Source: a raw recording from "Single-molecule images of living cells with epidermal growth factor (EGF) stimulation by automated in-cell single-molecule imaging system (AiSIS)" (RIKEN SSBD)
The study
The collection holds one short movie per well from the inner 60 wells of a 96-well plate (33 available), apparently imaged in sequence on one day. In the group's paper on this system, serum-starved CHO-K1 (Chinese hamster ovary) cells expressing human EGFR-GFP were found, focused and imaged automatically, and a robot added EGF (up to 60 nM) or mock solution.

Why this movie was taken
It is the field from well F9 (inferred from the file name), one of the automated series. Grey is GFP-tagged EGF receptor in the basal plasma membrane, by TIRF with 488 nm light; label and optics are inferred. A spot can be one receptor, a cluster or unresolved neighbours. EGF dose or mock is unknown; "AD" in the file name may mean after addition, delay unknown, and no addition is recorded during the movie. Single panel, 100 consecutive frames 33 ms apart (0 to 3.3 s), 37 µm across, 0.072 µm per pixel. Scaled to 8 bits (brightest spots may be clipped), lightly smoothed, fixed contrast, no time binning, no photobleaching correction; brightness cannot be compared between movies.

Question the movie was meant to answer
How are EGFR-GFP spots distributed in the basal membrane, and how do their positions, motion and brightness behave over 3.3 s?

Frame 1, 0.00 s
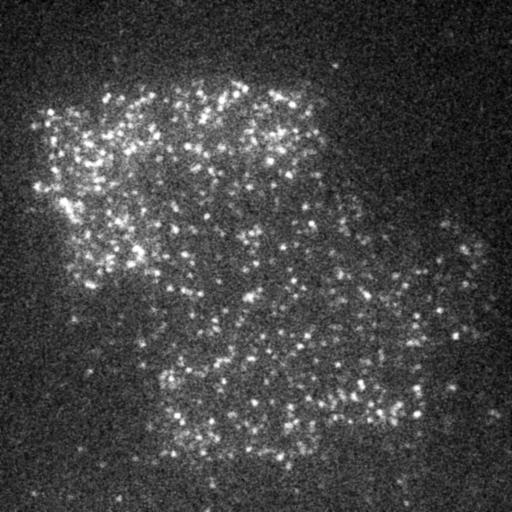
The EGF receptor is a single-pass membrane tyrosine kinase that carries growth-factor signals into the cell. In other work, unliganded receptors diffuse as monomers and some preformed dimers. EGF binding favours dimers and larger clusters, which phosphorylate their tails, recruit adaptors such as Grb2, move more slowly and may enter clathrin-coated pits. CHO cells have little or no EGFR of their own, so the GFP-tagged human receptor supplies most of this pathway. The movie tests how these receptors are arranged and how they move over 3.3 s, but whether this cell has met EGF is unknown.

At this moment the receptors lie as hundreds of discrete spots across a spread, adherent footprint about 30 µm wide, either one lobed cell or two touching cells. They are densest in one lobe, particularly toward its outer margin, and sparser through the middle and the opposite lobe, which has its own richer patches near the edge. Closer membrane-glass contact or membrane folds could also raise the signal there. Many spots are dim and compact, while a few merge into bright, elongated patches, such as one on the dense lobe's margin; these may be clusters, endocytic sites or unresolved neighbours. A few isolated spots outside the footprint are probably GFP or membrane fragments on the glass. One frame cannot show mobility.

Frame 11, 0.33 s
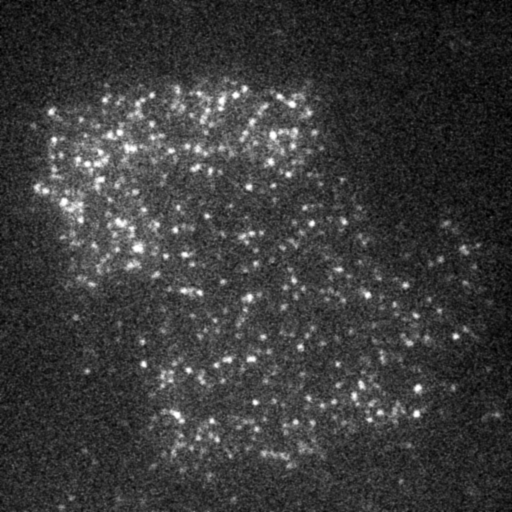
The receptors now separate by mobility: about half the spots resolved at the start still have a spot within 0.2 µm after 0.33 s, beyond what chance overlap would give, while the rest have moved, exchanged or gone dark. The held spots include the margin patch, a bright spot on the inner side of the dense lobe, a short row of spots below it and several singles in the opposite lobe. In other work on EGFR-GFP in CHO cells, receptors diffuse at about 0.1 µm²/s (PMC6650801), which would carry a free one roughly 0.4 µm in this time. Staying closer suggests confinement, probably by cortical actin, clustering or clathrin-coated pits; slow receptors also exist without EGF, so this does not reveal the dose. Between them, many dim spots shift, vanish or appear, though blinking and crossing neighbours look similar.

Both lobes and the middle lose the same share of signal, about 15%, while the footprint keeps its outline. Such an even loss is best explained by photobleaching, since bulk endocytosis normally takes minutes. The margin patch dims at one end but stays anchored, so it is not a chance overlap of fast receptors.

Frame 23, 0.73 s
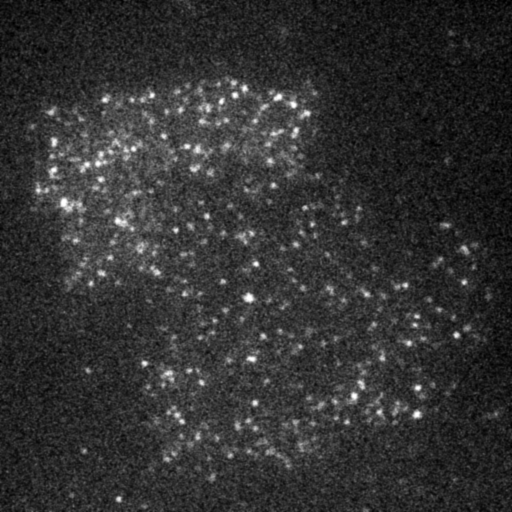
Slow receptors remain held in the membrane, but being held does not keep them visible. The margin patch, a pair on the inner side of the dense lobe and several singles in the opposite lobe stay within about 0.2 µm. The bright inner-lobe spot noted earlier flickers, then breaks into a dim blur, while the short row below it fades in place. Loss without clear travel suggests that GFPs bleach or blink within small clusters or unresolved neighbours, although receptors could also disperse; these sites are less durable than the first 0.33 s implied.

The dense lobe keeps losing spots while its outline holds, again fitting mainly bleaching. Against this trend, a spot in the middle of the footprint becomes more compact and somewhat brighter and stays so. It may have captured another receptor, or its neighbours or distance from the glass may have changed; this does not establish EGF-induced clustering. Dim spots elsewhere still exchange too quickly to link reliably.

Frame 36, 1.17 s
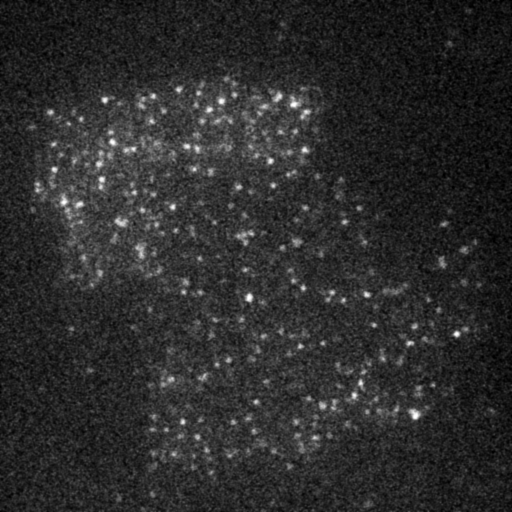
Receptor-rich sites remain anchored while their fluorescence rises and falls, so brightness here is a poor measure of stable cluster size. The clearest example is a held site near the outer edge of the opposite lobe: it dims by about 0.9 s, then by 1.10 s becomes brighter and broader than before, within about 0.2 µm of its starting position. A mobile receptor may have joined it or passed close by, or dark GFPs may have recovered; 0.1 s of increased signal cannot show binding. The mid-footprint spot also stays in place but fluctuates, so its earlier gain was less steady than I suggested.

Elsewhere, the margin patch and inner-lobe pair dim in place, and several singles disappear as the dense lobe keeps thinning within an unchanged outline. An isolated spot on the glass outside the cell vanishes too, where endocytosis cannot explain it, which supports bleaching, although detachment is possible. The loose group of spots above the mid-footprint site persists, probably several slow receptors in one small membrane region.

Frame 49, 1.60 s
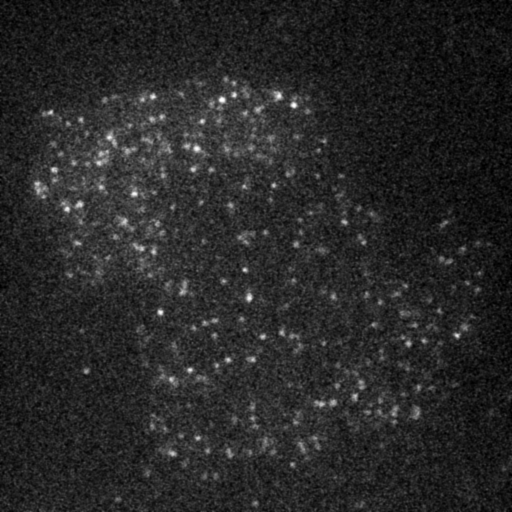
Receptors at several held sites switch between bright and dim in place, so much of the apparent turnover is GFP fluctuation rather than receptor traffic. One spot on the inner side of the dense lobe dims by about 1.30 s, recovers at the same position by 1.47 s and fades again by 1.60 s. GFP blinking is the simplest explanation, though small axial movements in the evanescent field or receptor exchange at one site could look similar.

The site near the outer edge of the opposite lobe loses its extra signal by about 1.30 s, holds near its original brightness until 1.40 s, then falls to a dim blur without leaving. Its gain above that level therefore lasted only about 0.2 s, longer than a chance crossing by a fast receptor but no sign of stable cluster growth.

A spot appears in the notch between the lobes, where there was almost no signal before, building from 1.40 to 1.47 s and then staying put, perhaps a recovered GFP or a newly captured receptor. The mid-footprint site also holds, while the dense lobe keeps thinning within its outline, consistent with bleaching.

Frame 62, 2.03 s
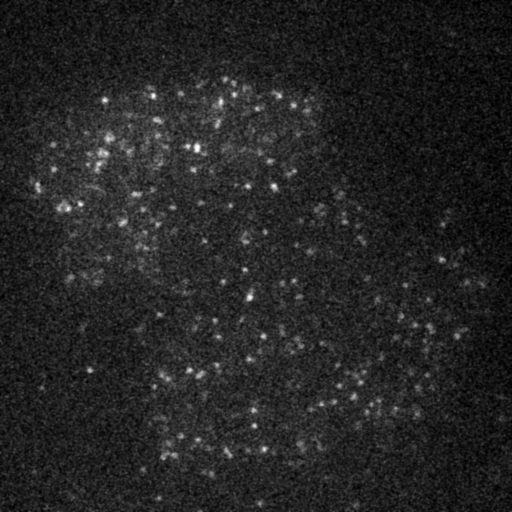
Receptors at held sites are gaining and losing signal on different timescales, so one mechanism probably does not explain it all. A spot on the inner edge of the dense lobe flares near 1.80 s and is gone by 1.90 s, as expected for GFP blinking or a passing receptor. The notch spot lasts longer: it drops by about a third at 1.67 s, holds until 1.77 s, then falls further to a dim remnant by about 1.87 s, roughly 0.4 s after it appeared. Loss in two stages in place suggests a few GFPs going dark one after another, though one receptor moving away from the glass could look similar.

In contrast, a site where the dense lobe thins into the middle brightens by 1.90 s and stays bright, while a site below the margin patch broadens into two close spots. Receptor arrival or GFP recovery could explain either. The mid-footprint site and loose group hold. An isolated spot on the glass also wanders by about 0.2 µm, so shifts that small do not demonstrate diffusion. The dense lobe keeps thinning at a similar rate at its outer edge and in its interior, consistent with bleaching.

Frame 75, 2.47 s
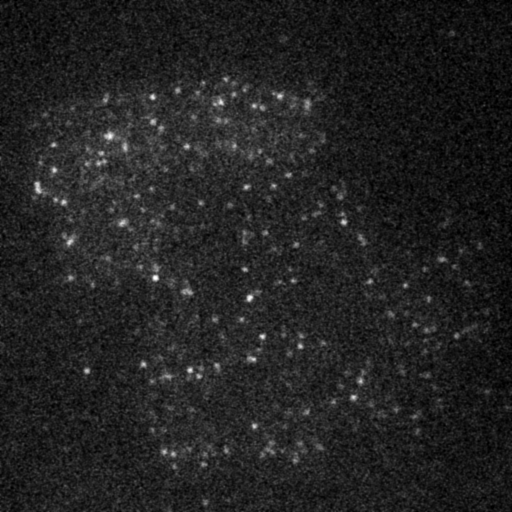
Receptors within individual membrane sites are losing fluorescence independently, which points to changes in single GFPs or small groups rather than movement of whole patches. In the inner-lobe pair, the brighter member holds to 2.17 s, weakens by 2.27 s and is gone by 2.33 s, while its neighbour stays visible in place. The double spot below the margin patch also falls to one dim spot, so its broadening did not mark lasting receptor accumulation. Bleaching or blinking explains both most simply, although one receptor could have diffused away.

A mobile receptor can also be followed for once: a dim spot about 1.1 µm from the anchored mid-footprint site at 2.23 s comes within about 0.5 µm by 2.40 s and stays near, as expected for diffusion past or toward a confined receptor, if it is the same one throughout.

In the dense lobe's interior, one held spot sharpens and brightens from about 2.27 s while the cluster beside it breaks into dimmer dots, so the same membrane region gains and loses signal. Another spot flares at the lobe's lower inner edge by 2.40 s and stays put through 2.47 s, too briefly to separate capture from GFP recovery. The loose group resolves into two spots, then blurs.

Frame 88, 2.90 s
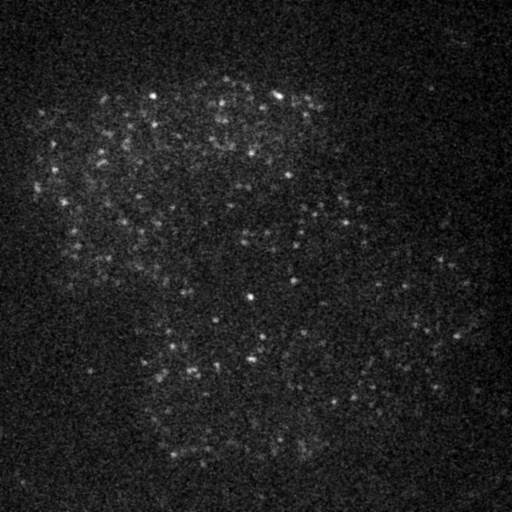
Receptor sites continue to hold their places in the membrane while their signals come and go, and the two recent gains in the dense lobe have now reversed. The flare at its lower inner edge collapses to a dim remnant by 2.53 s, so it lasted only about 0.1 s. The interior spot that sharpened fluctuates in place, then fades after 2.77 s. Neither was lasting receptor accumulation.

The isolated spot on the glass dims, recovers by 2.77 s and dims again, showing that such swings need no membrane traffic, though it may also move axially.

The dim spot beside the mid-footprint site closes in and can no longer be separated from it by 2.57 s. The site does not stay brighter: it spreads and loses about a third of its signal at 2.67 to 2.70 s, then is one compact spot at its usual brightness by 2.73 s. A mobile receptor probably passed or touched it without adding to it, while GFP blinking or small axial movement may explain the dip. Two sites along the dense lobe's upper margin remain bright, and the loose group resolves into two spots again. These probably mark slow or confined receptors with enough active GFP to stay visible. Spots below the margin patch disperse into dim dots as the lobe keeps thinning within its outline, still mainly bleaching.

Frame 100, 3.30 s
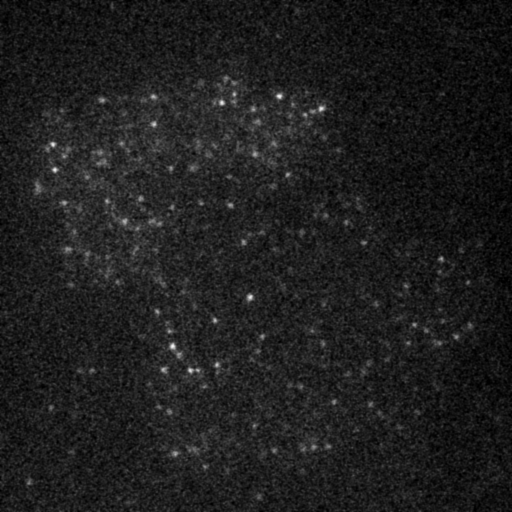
Receptors at the most durable sites remain anchored to the end of the movie while their neighbours go dark, so local confinement outlasts the signal of individual GFPs. The elongated site on the dense lobe's upper margin becomes one compact spot by 3.03 s, as if one of two unresolved neighbours bleached, blinked or left. The loose group falls to one dim, stationary spot, and a single spot near the mid-footprint site disappears within 0.07 s, as expected for one or a few GFPs. The mid-footprint site itself holds, dimming only slightly at 3.30 s.

Along the opposite lobe's edge near the notch, some receptors keep their places, perhaps because cortical actin or adhesion restrains them, while another lights up by about 3.00 s and peaks at 3.13 s. It lies within about 0.3 µm of the earlier notch spot, so a GFP may have recovered there or the place may capture receptors repeatedly. The isolated spot outside the cell fades by 3.17 s, leaving two faint spots about 0.9 µm apart on either side of it, so loose debris or separate particles can mimic movement.

Over 3.3 s, I see held and rapidly exchanging receptors within a steady outline, but no directed transport or lasting cluster growth. Mainly bleaching explains the loss; EGF exposure remains undetermined.

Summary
EGF receptors diffuse in the plasma membrane as monomers and some preformed dimers; in other work, EGF promotes dimers and clusters that signal, slow down and may enter clathrin-coated pits. Even without ligand, EGFRs switch between free, confined and immobile states within about a second (PMC4648588). Here the receptors began (0.00 s) as hundreds of spots, densest in one lobe of a footprint about 30 µm wide. By 0.33 s about half were held within about 0.2 µm while others shifted, exchanged or went dark, and this mixture lasted throughout. Held sites did not keep steady brightness: one near the opposite lobe's outer edge brightened around 1.10 s and collapsed after 1.40 s, an inner-lobe spot dimmed and recovered between 1.30 and 1.47 s, and a notch spot lasted about 0.4 s. Both lobes and the middle lost the same share of signal, about 60% by 3.30 s, while the outline held, so bleaching probably dominates; bulk endocytosis is normally slower. At 3.30 s the mid-footprint site was still anchored. I saw no directed transport or lasting cluster growth.

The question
The movie answers partly. Distribution is clear at 0.00 s: receptors are unevenly spread, about 1.1 resolved spots per µm² in the dense lobe and 0.3 elsewhere, with richer patches near edges. Motion is clear only for slow receptors: the mid-footprint site keeps its place throughout, and about 35 sites stay detectable at one place in at least 95 of the 100 frames. One mobile spot can be followed toward the mid-footprint site from 2.23 to 2.57 s, but most faster receptors exchange too quickly in this crowded membrane to link reliably, and glass spots wander by similar small distances, so I give no diffusion coefficients or mobile fractions. Brightness falls overall, and individual sites fluctuate in place, but blinking, bleaching, receptor exchange and axial movement are not separated, and clipping hides changes in the brightest spots, including the mid-footprint site in the first half. Cluster size and EGF response therefore remain unanswered.

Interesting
1. The mid-footprint site outlasts most neighbours, and a mobile spot that reached it around 2.57 s did not leave it brighter. It may be a coated pit or a small cluster holding several active GFPs. Anchoring is well supported; identity is a guess. Two-colour TIRF with clathrin light chain, plus bleaching-step counting, would test it.

2. The place in the notch lit up at 1.40 to 1.47 s, went dim, and lit again within about 0.3 µm at about 3.00 s. A GFP may have returned from a dark state, or the lobe's edge may capture receptors repeatedly. The two events are clear, but that they share one site is uncertain. More generally, spots at the footprint edge persist only slightly better than those inside, so edge accumulation is not established. Actin or paxillin labelling and a non-blinking tag would help.

3. The two lobes differ in receptor density from the start, yet fade in parallel. They may be two cells expressing different amounts, or one cell with uneven adhesion or folding. The difference is clear, its cause unknown. Nuclear staining and a second, uniform membrane dye in TIRF would separate these.

